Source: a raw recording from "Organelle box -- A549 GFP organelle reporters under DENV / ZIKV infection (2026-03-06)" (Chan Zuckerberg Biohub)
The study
Live A549 human lung adenocarcinoma cells, each well carrying one GFP-tagged organelle marker (MAP4, TOMM70, VPS35, ATG101, ATP1B3 or PEX3), were imaged in 3D every 6 h on a spinning-disk confocal, as uninfected controls or with Dengue or Zika virus.

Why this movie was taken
It is one of nine fields with the TOMM70 marker in the Zika virus well (D2), collected for comparison with Dengue fields (C2) and uninfected fields (A2, B2). It was not chosen for what it shows. Left: GFP-TOMM70 (mitochondrial outer membrane), a maximum projection that may not span the cells' whole depth, shown with gamma 0.7; the brightest parts can saturate. Right: label-free phase of the same field, one plane. Scale 0.353 µm per pixel. Four frames, at 0, 6, 12 and 18 h after the first frame; filming began a few hours after virus was added, and no dose is given. No channel reports which cells are infected. Cells can move, divide or detach unseen between frames. Bleaching, drift and focus are not corrected. Fields of one well may overlap and are not independent replicates.

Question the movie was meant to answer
Do the shape, distribution or brightness of mitochondria, and the cells' form and number, change over 18 h in a Zika virus-treated well, and if so how, compared with the other conditions?

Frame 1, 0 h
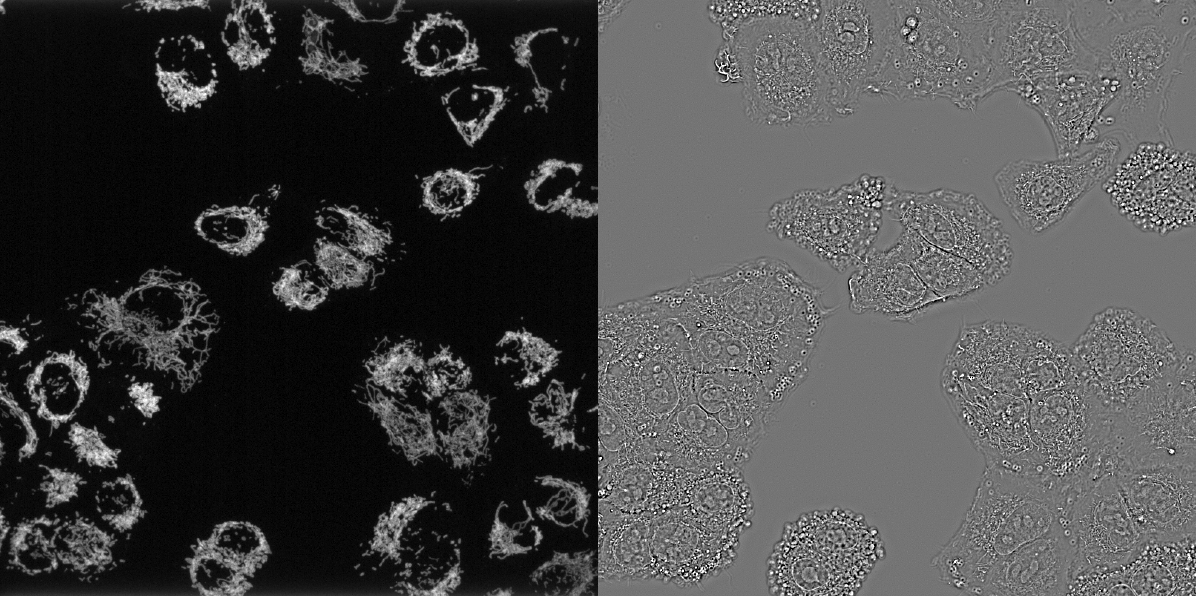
These A549 cells, derived from lung epithelium, depend on a mitochondrial network that continually fuses, divides and travels along microtubules while supplying ATP and metabolites. TOMM70 sits in the outer membrane as an import receptor for proteins made in the cytosol, so its GFP tag outlines each mitochondrion but does not report membrane potential or respiration. In other work, TOMM70 also supports antiviral signalling through MAVS, and Zika virus, which replicates on remodelled ER, can shift the balance between mitochondrial fusion and fission. The experiment asks whether that network, or the cells themselves, change as infection could progress.

At this early stage the cells are attached, mostly in flat islands with clear borders and intact nuclei, and open substrate remains between them. Most gather their mitochondria around the nucleus. One broad cell in the left-hand island spreads long, branched tubules well into its cytoplasm, whereas its neighbours hold dense, compact clusters, and a cell near the upper edge has several separate dots beside its main mass. A few compact cells are packed with granules in phase, possibly lipid droplets or vesicles. This variety probably reflects differences in spreading and metabolic state; with no infection marker, none of it can be assigned to virus.

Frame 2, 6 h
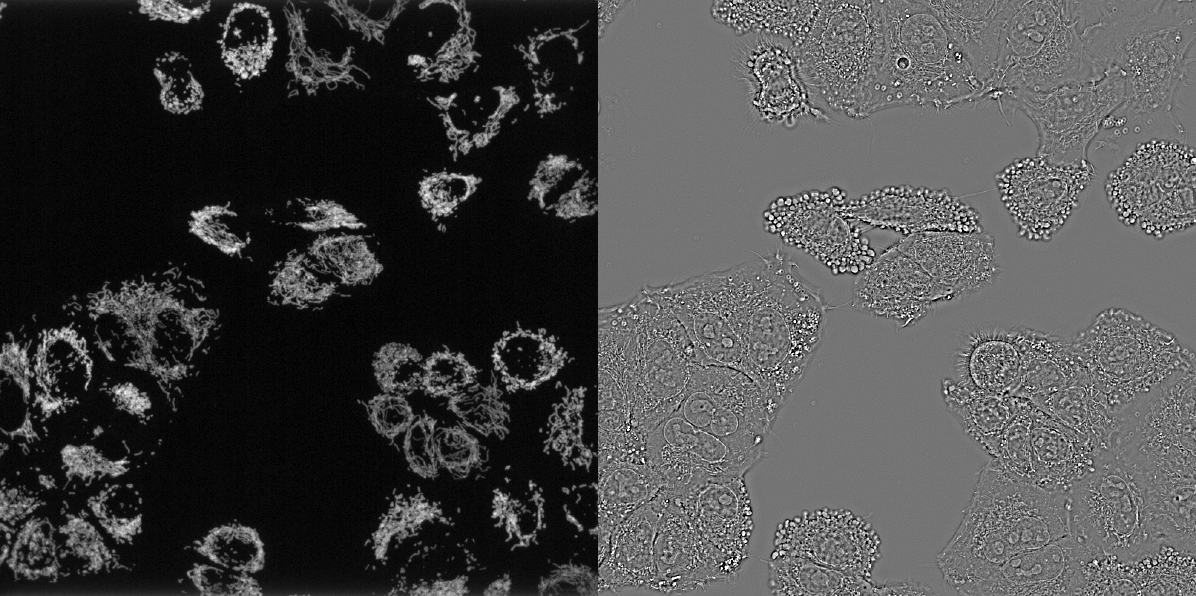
Over these 6 h the cells remodel individually, and their mitochondria do not all change the same way. The broad cell in the left-hand island loses many of its long peripheral tubules, leaving a denser mesh and short separate pieces around two nuclei. Phase shows both nuclei at 0 h too, with no border between them, so the cell is probably binucleate. Its neighbours below and the lower-right cells also hold shorter pieces, as fission, swelling or transport could produce, whereas the lower central island holds long, looping tubules and spread upper-edge cells keep theirs.

Division is the clearest event. The lower central island grows from about four cells to six, with smaller mitochondrial rings, and one of these has rounded into a dome fringed with retraction fibres, the shape of a cell in mitosis. At upper left, a formerly flat cell is now small, hourglass-shaped and similarly fringed; late division or simple retraction could explain this.

The triangular cell at upper right and two in the central group contract and become rimmed with refractile granules or blebs, perhaps through reduced adhesion or stress. No widespread death is seen, and nothing here identifies infected cells.

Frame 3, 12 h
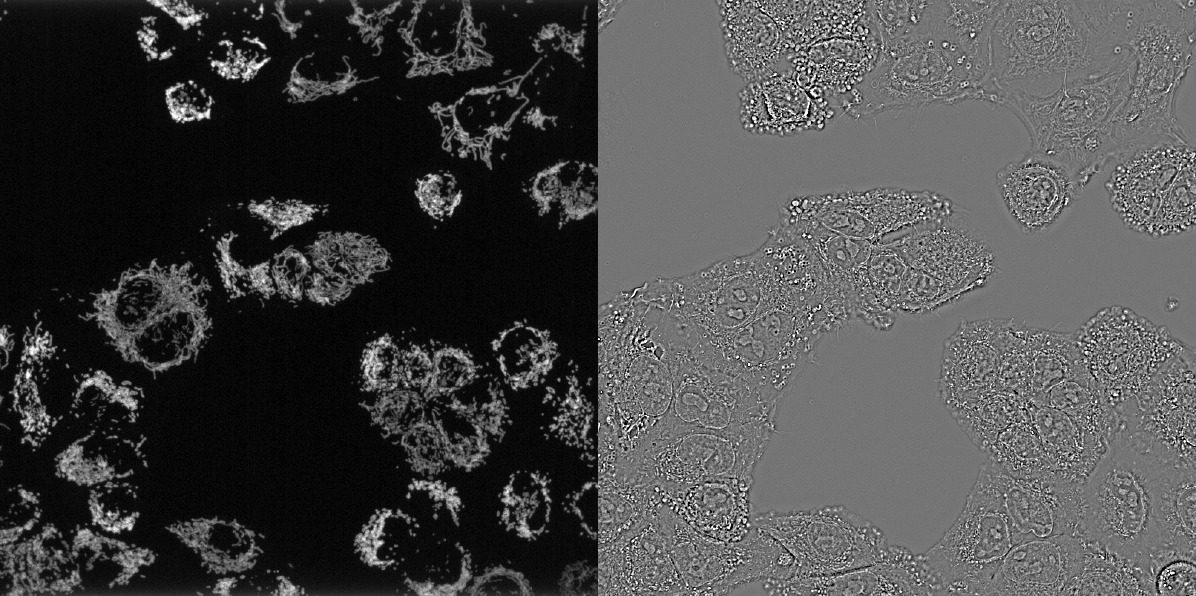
Contraction reverses in some cells while others begin it. The two blebbed central cells and the granule-rimmed pair at the bottom lose much of their fringe and join neighbouring islands, so their earlier state probably reflected transient contractility rather than commitment to death. Meanwhile cells at upper left that were flat become compact and granule-rimmed, as does one in the lower part of the left-hand island. The isolated upper-right cell loses its granules but stays small, its mitochondria packed into a compact ball.

Mitochondria shorten more widely now. The lower central island exchanges its long tubules for short pieces, with over 40% more free ends per length of network, and the left-island and upper-left cells hold short, thick fragments or dots. Fission or swelling could explain these forms, as could cell shape or recent division. Spread cells at the upper edge keep long tubules. The broad left-hand cell draws its mitochondria into two joined rings around its two nuclei, with tubules still continuous, which favours inward redistribution there.

Proliferation continues: the rounded cell of the lower island has been replaced by what look like two daughters, a new small ring suggests a division in the central group, and another cell is rounded at the lower-right corner. With no infection marker, Zika cannot be credited from this field alone.

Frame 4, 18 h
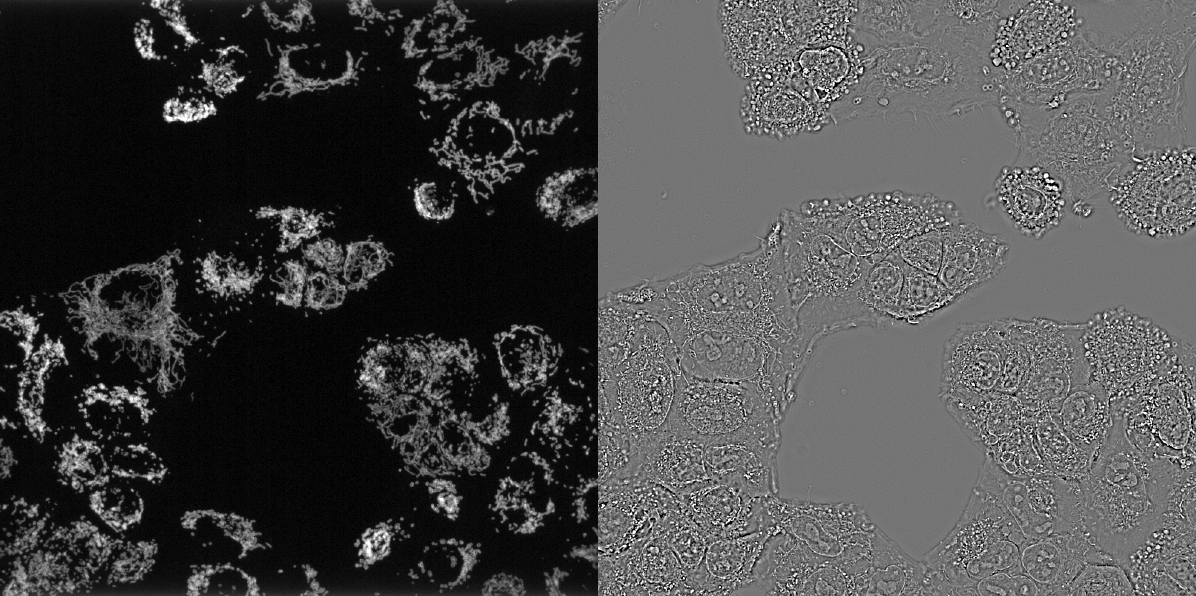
Across most of the field mitochondria are now shorter than at the start, although one cell shows that long networks can still form. The broad left-hand, probably binucleate, cell sends its mitochondria outward again: the two neat rings open into long, branched tubules reaching toward its edge, consistent with microtubule-based transport coupled to spreading. Its neighbour in the central group instead holds a compact mass surrounded by scattered short pieces, and short rods or dots fill the lower island, the left island and the lower-right cells. Even the spread upper-edge cells have somewhat shorter, more broken tubules. Overall, free ends per length of network are about 30% more frequent than at 0 h; in three uninfected fields the same measure changed by 10% or less. Increased fission or reduced fusion would explain this, but swelling and cell shape could contribute.

Proliferation probably continues. The large mitochondrial mass in the central group is now several smaller clusters, matched in phase by small cells with sharp borders, though rearrangement could contribute.

Contraction also recurs: a cell at the upper edge is compact and granule-rimmed, and the isolated upper-right cell regains its rim, with its mitochondria in a dense crescent. That cell may be under lasting stress, but its death is not shown. Network collapse and obvious cell loss are absent. A Zika effect is possible, yet infected cells remain unidentified.

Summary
A549 cells keep reshaping and moving a mitochondrial network by fusion, fission and transport along microtubules. TOMM70 marks its outer membrane but not its function. At 0 h, cells in separate islands already ranged from long tubules to compact perinuclear clusters. By 6 h several cells had contracted and become granule-rimmed, while the lower central island grew from about four cells to six, one rounded as in mitosis; two apparent daughters replaced it by 12 h. By then most of the contracted cells had respread, but others at upper left and lower left had contracted. The left, central and bottom cell groups came into contact. The broad left-hand cell, which shows two nuclei throughout and is probably binucleate, held its mitochondria in two rings at 12 h and sent tubules outward again by 18 h. Elsewhere short, separate mitochondria spread: in the left island and lower-right cells from 6 h, in the lower island from 12 h, and mildly in the upper-edge cells by 18 h. The population kept growing.

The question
Yes for mitochondrial shape, though not for cause. Free mitochondrial ends per length of network rose stepwise, by about 30% over 18 h, and the share of signal in very short pieces went from about 5% to 8%. A second Zika field rose by about 25%, mostly between 6 and 12 h. Three uninfected fields, from two wells, changed by -5 to +9%, and one Dengue field by about 12%, not clearly different from no change. A Zika-associated shift toward shorter mitochondria is therefore likely in these fields, but they come from one Zika well, no channel marks infected cells, and projection and cell shape affect the measure. Other work reports Zika-induced fragmentation in neural cells at 24 h (PMC7785723) and in trophoblast cells from 4 h, through NS4A and DRP1, but elongation in another cell type (PMC10539660). Average brightness within mitochondria hardly changed, and few points saturate. Cell-covered area grew from about 60 to 66%, less than in the uninfected fields (gains of 13 to 25 points), although starting density differed. Cells divided, with no obvious loss; 18 h may be too early for A549 death, since Zika's effect on impedance was greatest at 3 days in other work (PMC9431523).

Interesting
1. Mitochondria shorten in most cells while the broad left-hand cell rebuilds long tubules within 18 h. Unequal infection, spreading or cell-cycle state could set the difference; the contrast is clear, its cause unknown. Relating mitochondrial length to cell area, then staining viral antigen and phosphorylated DRP1 in the same cells, in Zika and uninfected wells, would separate these.

2. Several cells contract with refractile rims at 6 h, then respread by 12 h as others contract; the isolated upper-right cell loses its rim, stays small and regains it by 18 h. Similar granule-rimmed cells occur in uninfected fields, so this is probably ordinary, reversible contractility rather than a mark of infection. Mechanism is uncertain. Imaging every few minutes with membrane, lipid-droplet and caspase reporters, with or without ROCK inhibition, would test it.

3. The merged islands border open substrate along smooth, concave edges by 18 h, especially on the left. A shared actin cable could bridge the cells, although simple spreading would also fit; confidence is low. Live actin and myosin imaging, with laser cutting of the edge, would test for tension.

